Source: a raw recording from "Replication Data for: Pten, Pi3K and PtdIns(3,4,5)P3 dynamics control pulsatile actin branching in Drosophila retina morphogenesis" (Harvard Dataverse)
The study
The authors film living Drosophila retinas (pupal, inferred; exact age not recorded) by confocal microscopy, usually one projected stack a minute for about an hour. They compare wild-type eyes with eyes altered in Pten, Pi3K or Rac, using reporters of junctions, F-actin, myosin II, Abi, PIP3, Rac1, Pi3K and Pten. Pi3K makes the membrane lipid PIP3 and Pten removes it.

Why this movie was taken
It is one of several recordings of the PIP3 sensor, collected so that eyes mutant for Rac1 and Rac2 (EGUF method), like this one, can be compared with wild-type and pten3 mutant eyes. Grey is tGPH, a GFP-tagged PH domain that binds PIP3. The view is face-on: each ommatidium has four cone cells inside two primary pigment cells, surrounded by lattice cells and bristles. There is one panel, 71 frames about 60 s apart (0 to 70 min), 0.106 µm per pixel, and no recorded stimulus. Images were z-aligned, smoothed and projected; two projections, apparently from different depths, are merged by pixelwise maximum, so depth is lost. The eye is curved and the slab thin, so dark edges, a changing visible area or fading can reflect focus drift or bleaching, and whole-field jumps are probably movement.

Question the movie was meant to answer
How is the PIP3 sensor distributed among the cells and contacts of a Rac1 Rac2 mutant retina, and does its level change over time?

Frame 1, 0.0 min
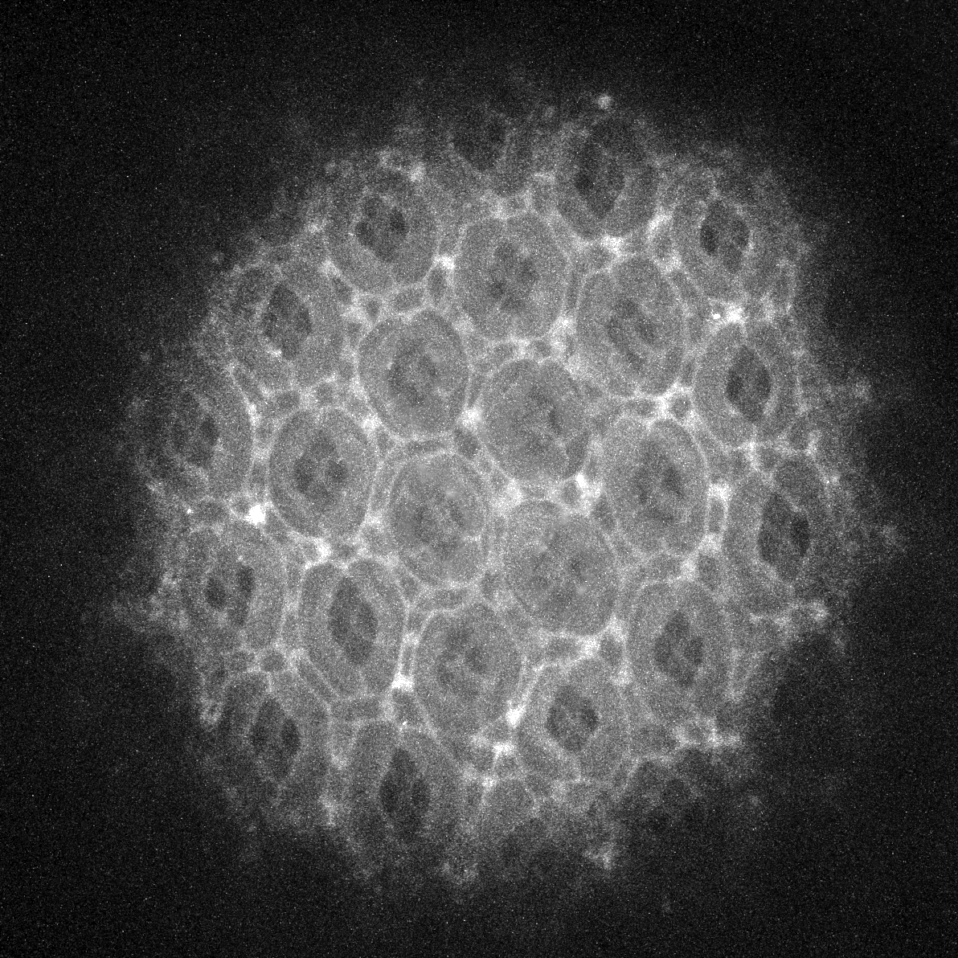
This is a fly retinal epithelium in which each ommatidium's four cone cells sit inside a pair of primary pigment cells, and lattice cells and bristle groups fill the gaps between units. In epithelia generally, Pi3K makes PIP3 at the membrane and Pten removes it. PIP3 can help activate Rac, which drives branched actin assembly through the SCAR/WAVE complex (which contains Abi), and in some cells Rac feeds back on Pi3K. Removing Rac1 and Rac2 therefore tests whether PIP3 still accumulates at contacts, and whether it fluctuates, without that output.

At the start, the mutant eye still has recognisable ommatidia with paired primary cells, so the basic cell arrangement has formed. tGPH is enriched along the primary–lattice and lattice–lattice borders, and most strongly at compact spots where several lattice or bristle-group cells meet, so PIP3 is probably still present there. Crowded, overlapping membranes in the merged projection could also brighten those spots. The primary cells carry a diffuse signal, probably mostly unbound cytoplasmic sensor. Cone cells are dimmer, especially in outer ommatidia, where the curved eye is cut at a different depth, and their mutual contacts stand out only weakly. One frame cannot show whether these levels are stable, or differ from wild type.

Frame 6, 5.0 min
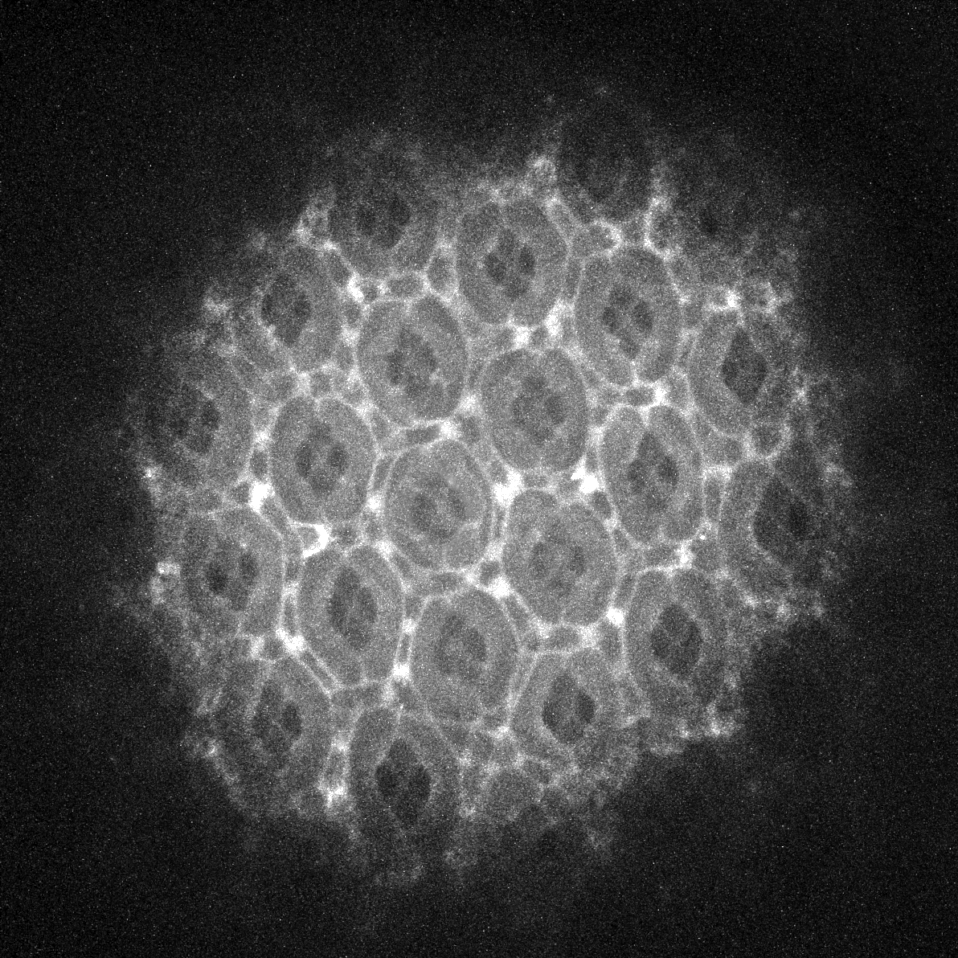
The retina keeps its cell arrangement over these five minutes, with no visible neighbour exchange, but the lattice is already changing which contacts carry tGPH. Sensor stands out more sharply along primary–lattice and lattice–lattice contacts, and a pair of meeting points just right of centre becomes among the brightest in the eye. A meeting point above left of centre appears only between 4 and 5 min, while a compact site below centre that was bright at 0 min has faded by 5.

The general sharpening does not yet show a rise in PIP3. In the central ommatidia the four cone cells have become darker and more distinct from their primary cells, as they already were in outer units, while ommatidia along one edge have faded. A curved eye sampled slightly closer to its outer, apical surface would produce all of this together, along with the small shift of the whole tissue. That supports depth, rather than a difference between ommatidia, as the reason outer cone cells first looked dimmer.

A uniform depth change does not easily make one contact fade while others brighten, so some of the site-by-site change is probably local. Recruitment near apical junctions thus persists without Rac1 and Rac2, but new Pi3K activity remains unproven.

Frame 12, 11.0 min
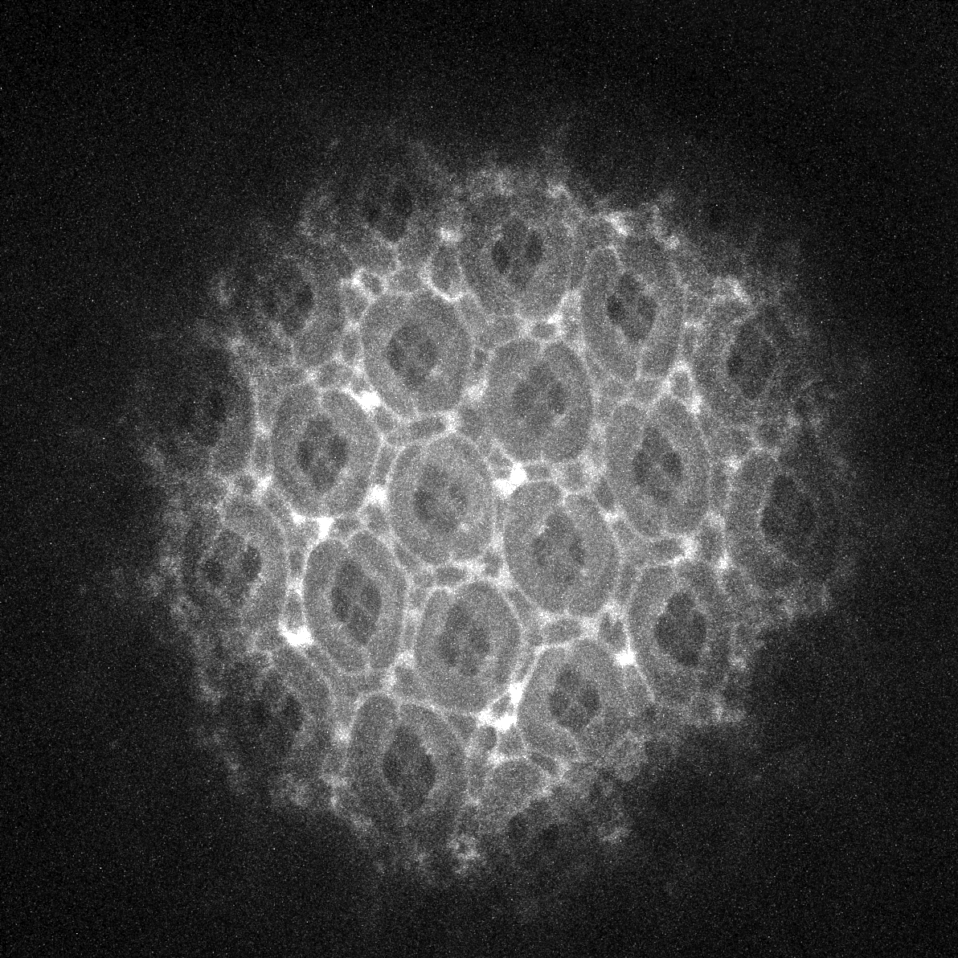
The lattice keeps its neighbours, but tGPH is being redistributed among its meeting points on a scale of a few minutes. Below the central ommatidia, one lattice or bristle-group site goes from faint to among the brightest in the eye, rising mainly from 8 to 10 min and staying bright at 11. A strong site just right of centre, still bright at 9 min, has faded by 11, while another close beside it stays bright.

These opposite changes among nearby cells are hard to explain by bleaching or uniform focus drift, though local tilting or bulging could contribute. Local PIP3 turnover is therefore possible without Rac1 and Rac2. Equally, small lattice cells that narrow at the apex would crowd membrane and sensor together; wild-type lattice contacts are known to contract and expand repeatedly. Without a separate membrane marker, the two cannot be distinguished.

Primary cells show no matching bursts. Fading of the upper rim and darkening of central cone cells continue the earlier depth shift.

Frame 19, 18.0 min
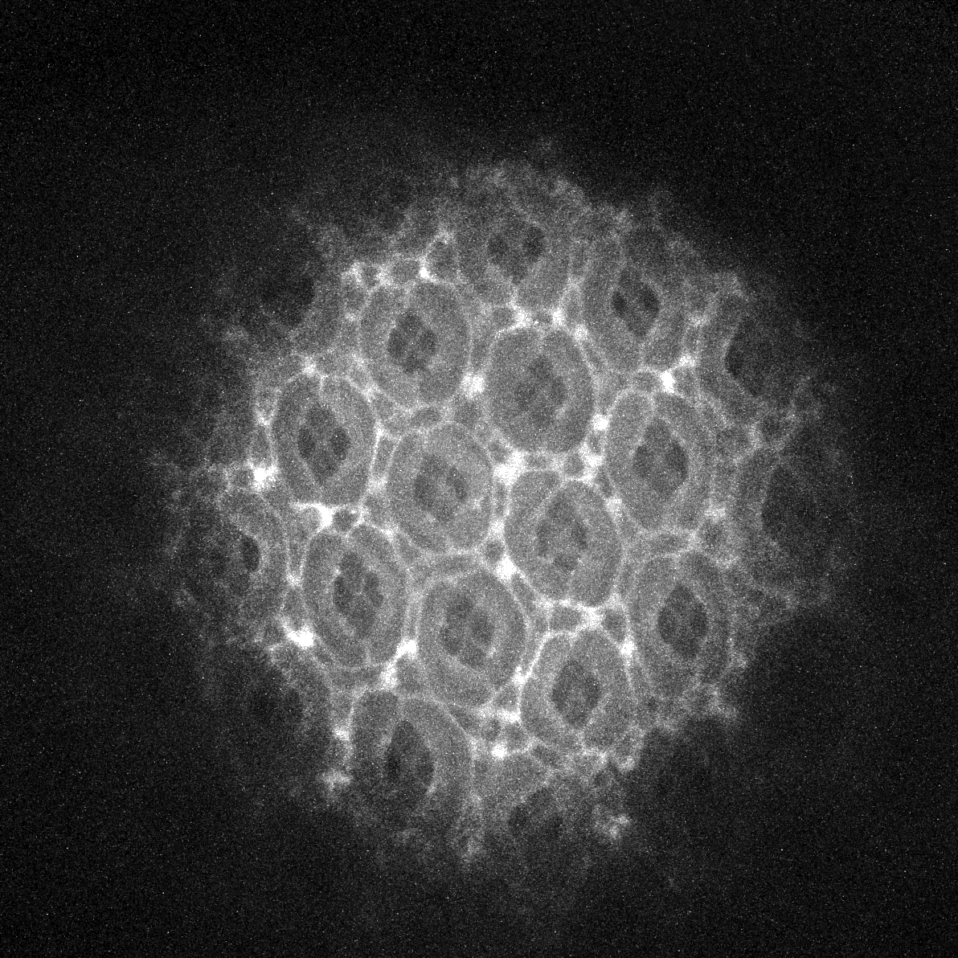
Membrane-associated sensor in the lattice is turning on and off site by site, rather than building up across the eye. Around one ommatidium above and left of centre, the junction it shares with its lower-left neighbour stays bright to 13 min, weakens at 14 and is faint by 16, while the junction toward its right neighbour, faint until 14 min, becomes bright by 16 and remains so. Another site at the left margin brightens by about 12 min and persists. The site below the central ommatidia that flared by 10 min has since weakened, so its brightening was transient.

Several other meeting points stay bright throughout, and the primary cells show no comparable bursts. Opposite changes on two sides of one ommatidium make bleaching or uniform focus drift unlikely as the cause. Local PIP3 fluctuation without Rac1 and Rac2 therefore fits better than before, but transient apical narrowing that crowds membrane could also produce it. Further dimming of outer ommatidia probably reflects depth.

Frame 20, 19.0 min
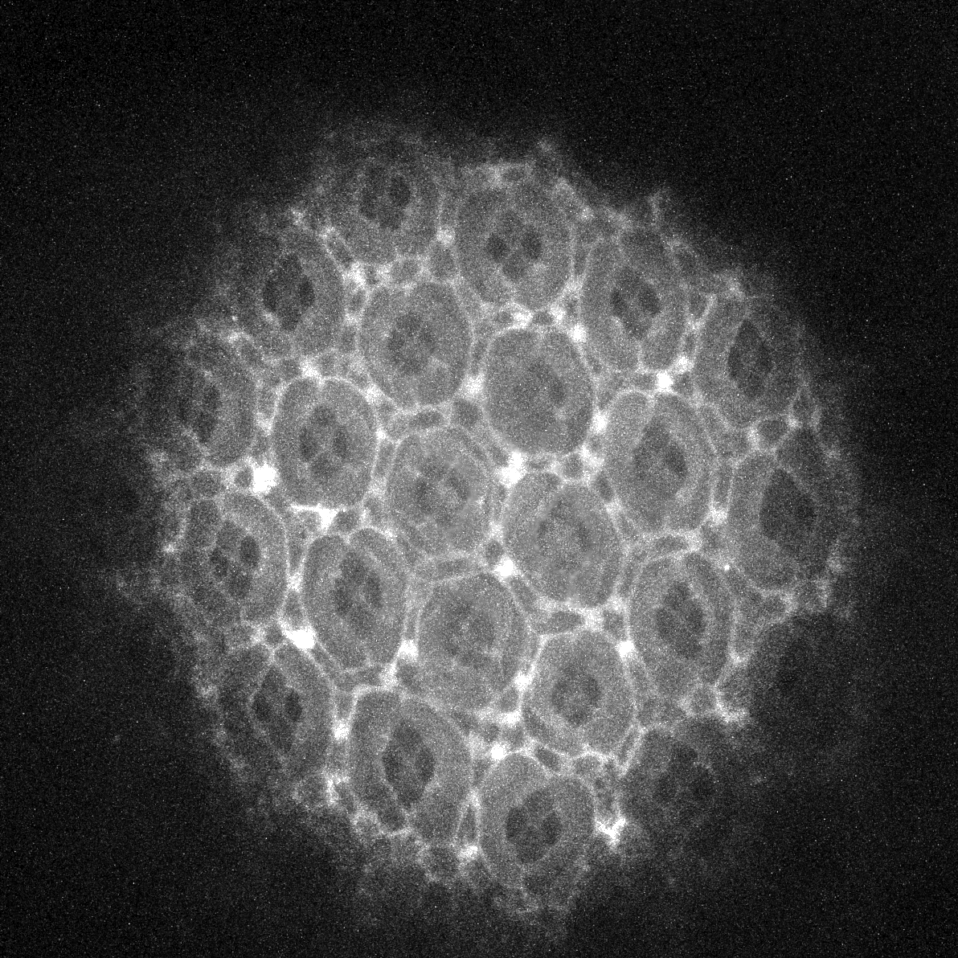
The retina has not changed its PIP3 across the tissue in this minute. The sampled depth has jumped, probably through refocusing. A ring of outer ommatidia that had faded returns at once with cone cells, primary cells and lattice intact, so their earlier dimming was not lost sensor or damage.

Cone cells in the central ommatidia simultaneously become brighter and blend into their primary cells, while those in the recovered outer ring are dark and sharply outlined. On a domed eye, a slab moved inward would cut the centre deeper and the rim nearer its apical surface. This strengthens depth as the cause of differences in cone-cell signal.

Several lattice meeting points, including those at the left margin and below the central ommatidia, stay bright across the jump. Their sensor enrichment therefore probably spans some depth, although the merged projection may help preserve it. Lattice brightness before and after this step cannot be compared directly, so site-by-site fluctuations need a new baseline.

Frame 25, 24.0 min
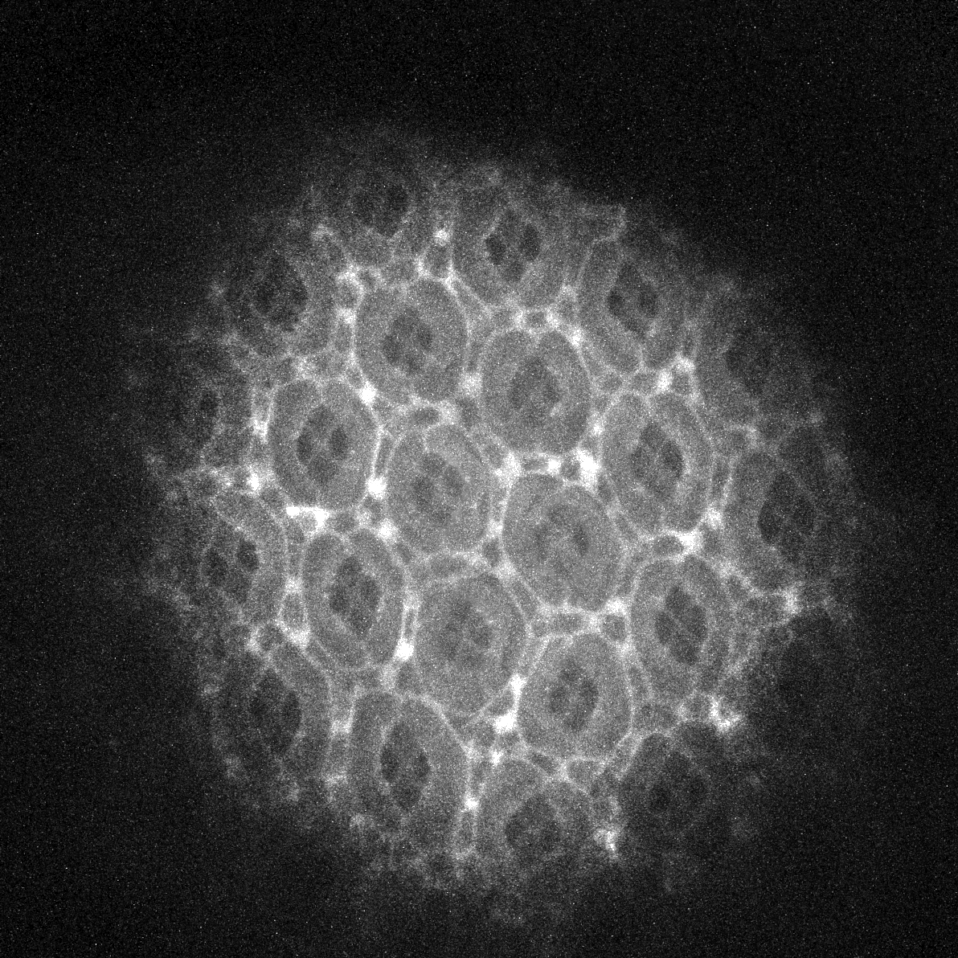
PIP3 sensor is again being redistributed among lattice contacts, with some rising as others fall. A contact just right of centre brightens by about 21 min and stays strong, and the junction between the left-central ommatidium and its right neighbour becomes prominent from about 22 min. Meanwhile the strong left-margin site stays bright to 22 min and then weakens, and a site just below centre fades. Farther below centre, a lattice contact between two ommatidia brightens at 20–22 min and partly subsides by 24 min. A bright contact along the lower edge of the left-central ommatidium persists throughout.

These changes follow the refocusing step, so fluctuation does not depend on comparing across it. Local PIP3 turnover without Rac1 and Rac2, or cyclic apical narrowing that crowds membrane, could each explain them.

The outer ommatidia fade and central cone cells darken again, so slow depth drift has probably resumed, and left-margin fading may be partly that. Primary cells still show no local bursts.

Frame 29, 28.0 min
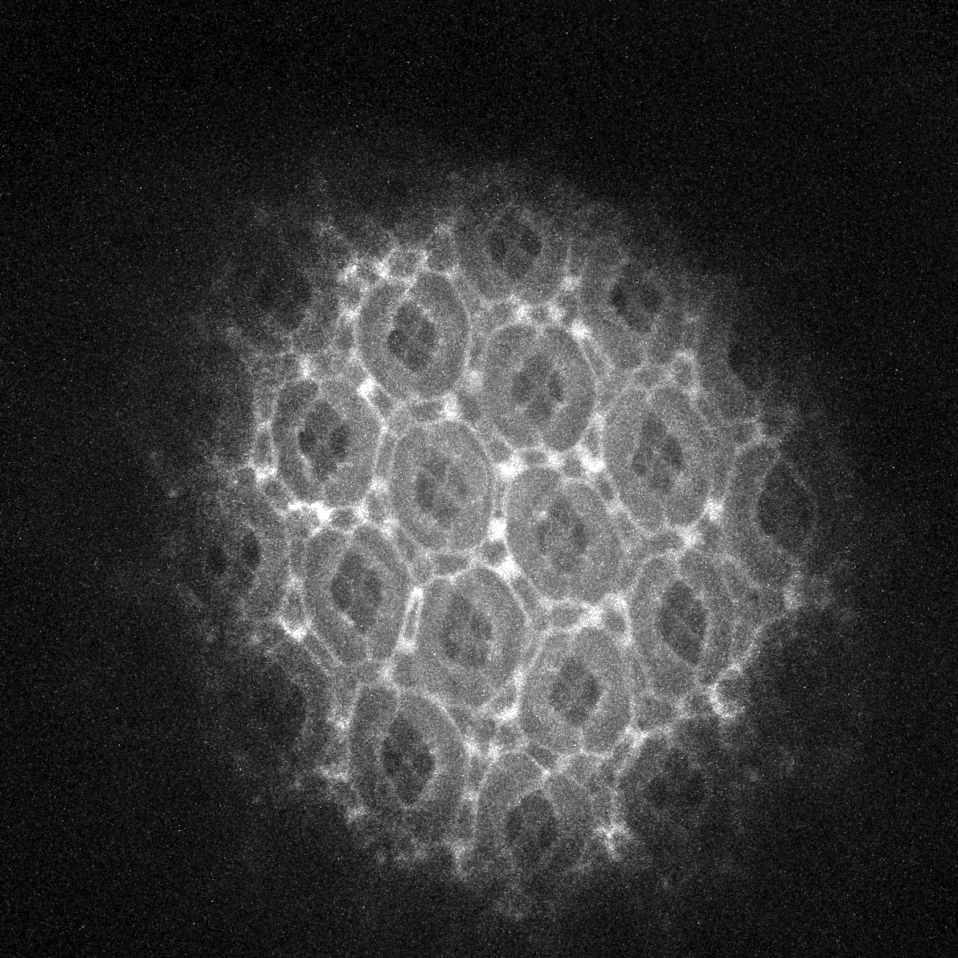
The lattice keeps moving tGPH between contacts, and in one cell the sensor shifts from one end to the other. In the thin lattice cell between the two ommatidia below and left of centre, the bright meeting point at its lower end gives way from 26 to 27 min as its upper end brightens, and the upper end stays bright at 28. Its two long borders with the flanking primary cells remain separate lines around a darker interior, but along most of their length they are scarcely brighter than at 24 min. The change is therefore an exchange between the cell's two ends rather than recruitment along its whole perimeter.

Because the cell stays open throughout, collapse of its whole apex is unlikely to be the cause. Local PIP3 production or retention at one end and loss at the other would fit, without Rac1 and Rac2; so would membrane crowding confined to each end contact.

Elsewhere, the contact between the two most central ommatidia strengthens at 26–27 min, whereas the meeting points just right of centre and farther below centre are weaker at 26–28 than at 24. Apical crowding remains possible at these compact sites.

Rim fading and darker central cone cells suggest continuing depth drift; primary cells show no comparable bursts in their interiors.

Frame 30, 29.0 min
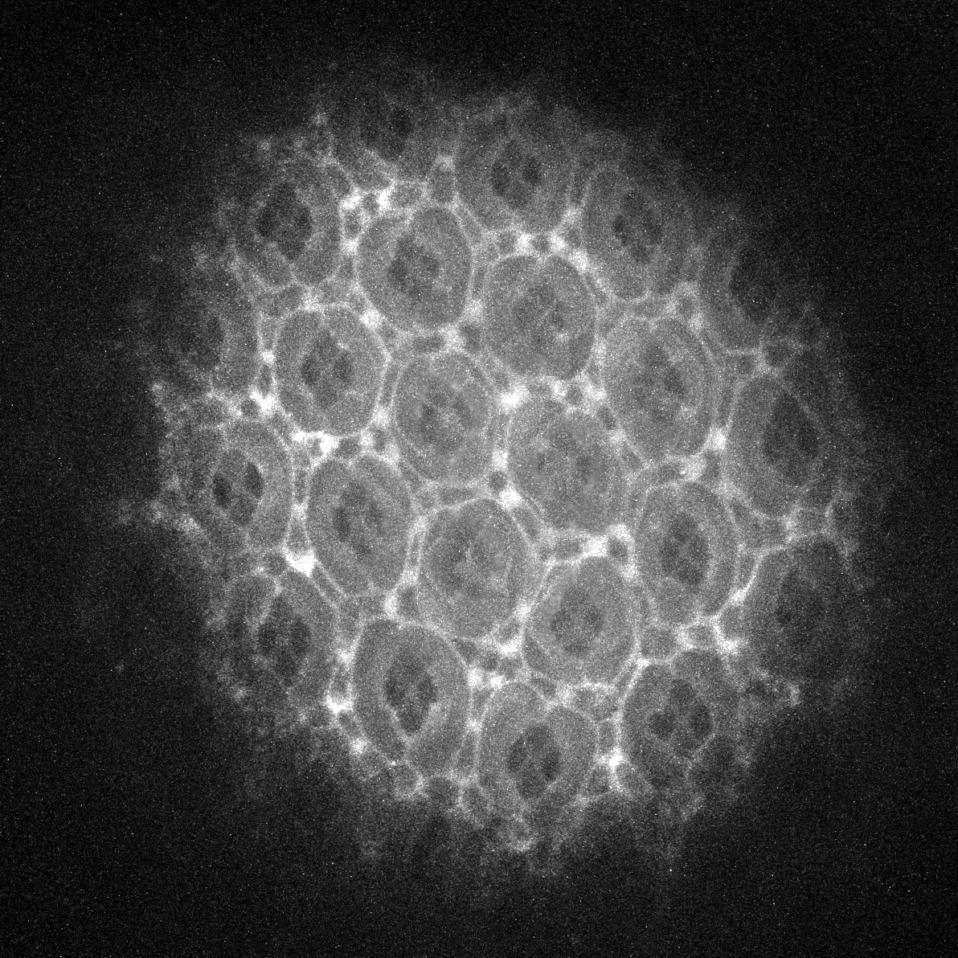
The tissue has not redistributed PIP3 in this minute. The whole retina has shifted together by about 7 µm and been resampled deeper, as at 19 min. Faded outer ommatidia return with cone, primary and lattice cells in place, while central cone cells brighten until they nearly match their primary cells. No neighbours have exchanged.

The step works as a depth test for the lattice. Compact tGPH sites between the most central ommatidia, and those along the lower edge of the left-central ommatidium, remain bright, so their enrichment probably extends along the cells' depth, although the merged projection could help preserve it. In the thin lattice cell below and left of centre, the two long borders are still separate but stand out less than at 28 min, and the bright upper end is weaker. Contrast along that cell therefore depends partly on depth.

Fluctuations without Rac1 and Rac2 must again be judged from this new baseline.

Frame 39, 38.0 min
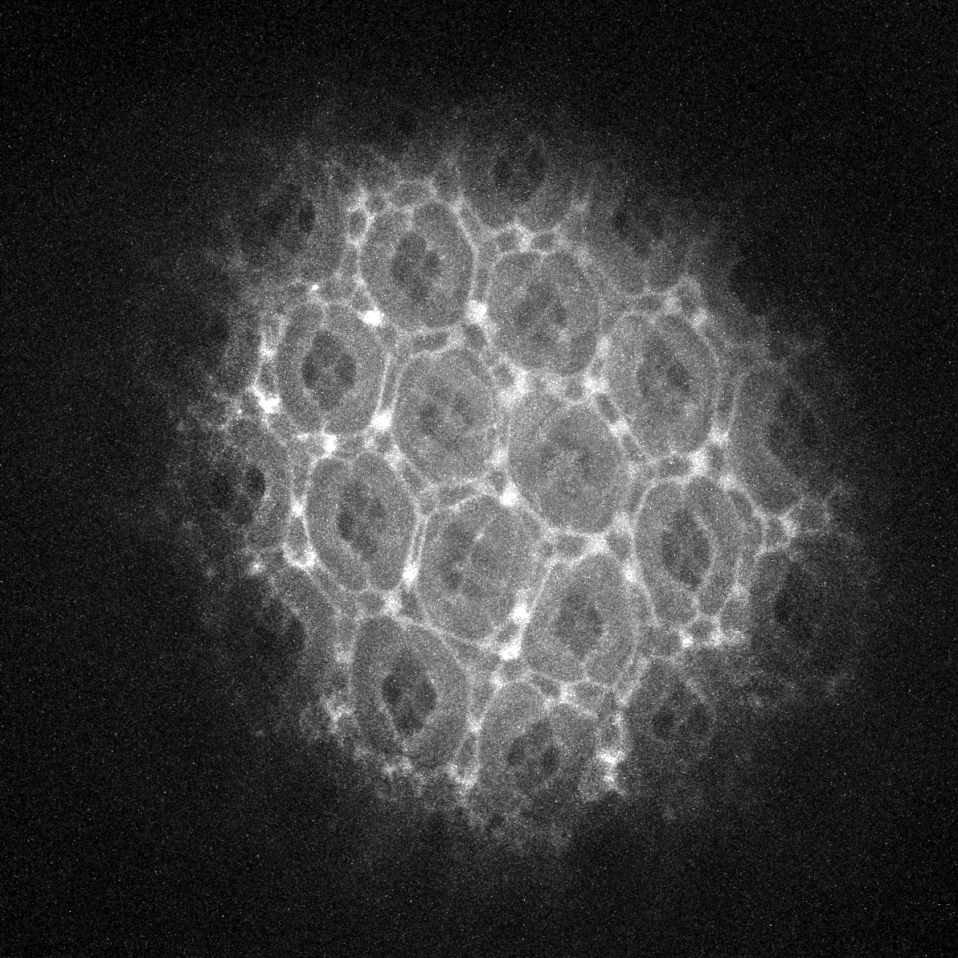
The lattice again redistributes tGPH site by site from the new baseline. A junction below centre that was strong at 29–30 min weakens by about 34, while the junction between the left-central ommatidium and its right neighbour strengthens at about 34–35 and is still bright at 38. That same contact was prominent earlier, so enrichment may recur there, although refocusing interrupted the record. Between the two lowest ommatidia, one contact flares at 34–35 min and subsides by 38. The meeting point where the three most central ommatidia come together dims at about 31–34 min and is bright again by 36–38, a complete dip and recovery within one depth run. A meeting point just above it stays bright throughout, so these changes are not a uniform loss of sensor.

At the lower left, a compact bright corner gives way by 36–38 min to sensor outlining a small cell with a dark interior. An apex relaxing and spreading its membrane could do this, as could PIP3 turnover or depth drift.

Rim fading shows that this drift has resumed. Primary-cell interiors show no bursts and neighbours have not exchanged, so without Rac1 and Rac2 the fluctuations remain a lattice property, their cause unresolved.

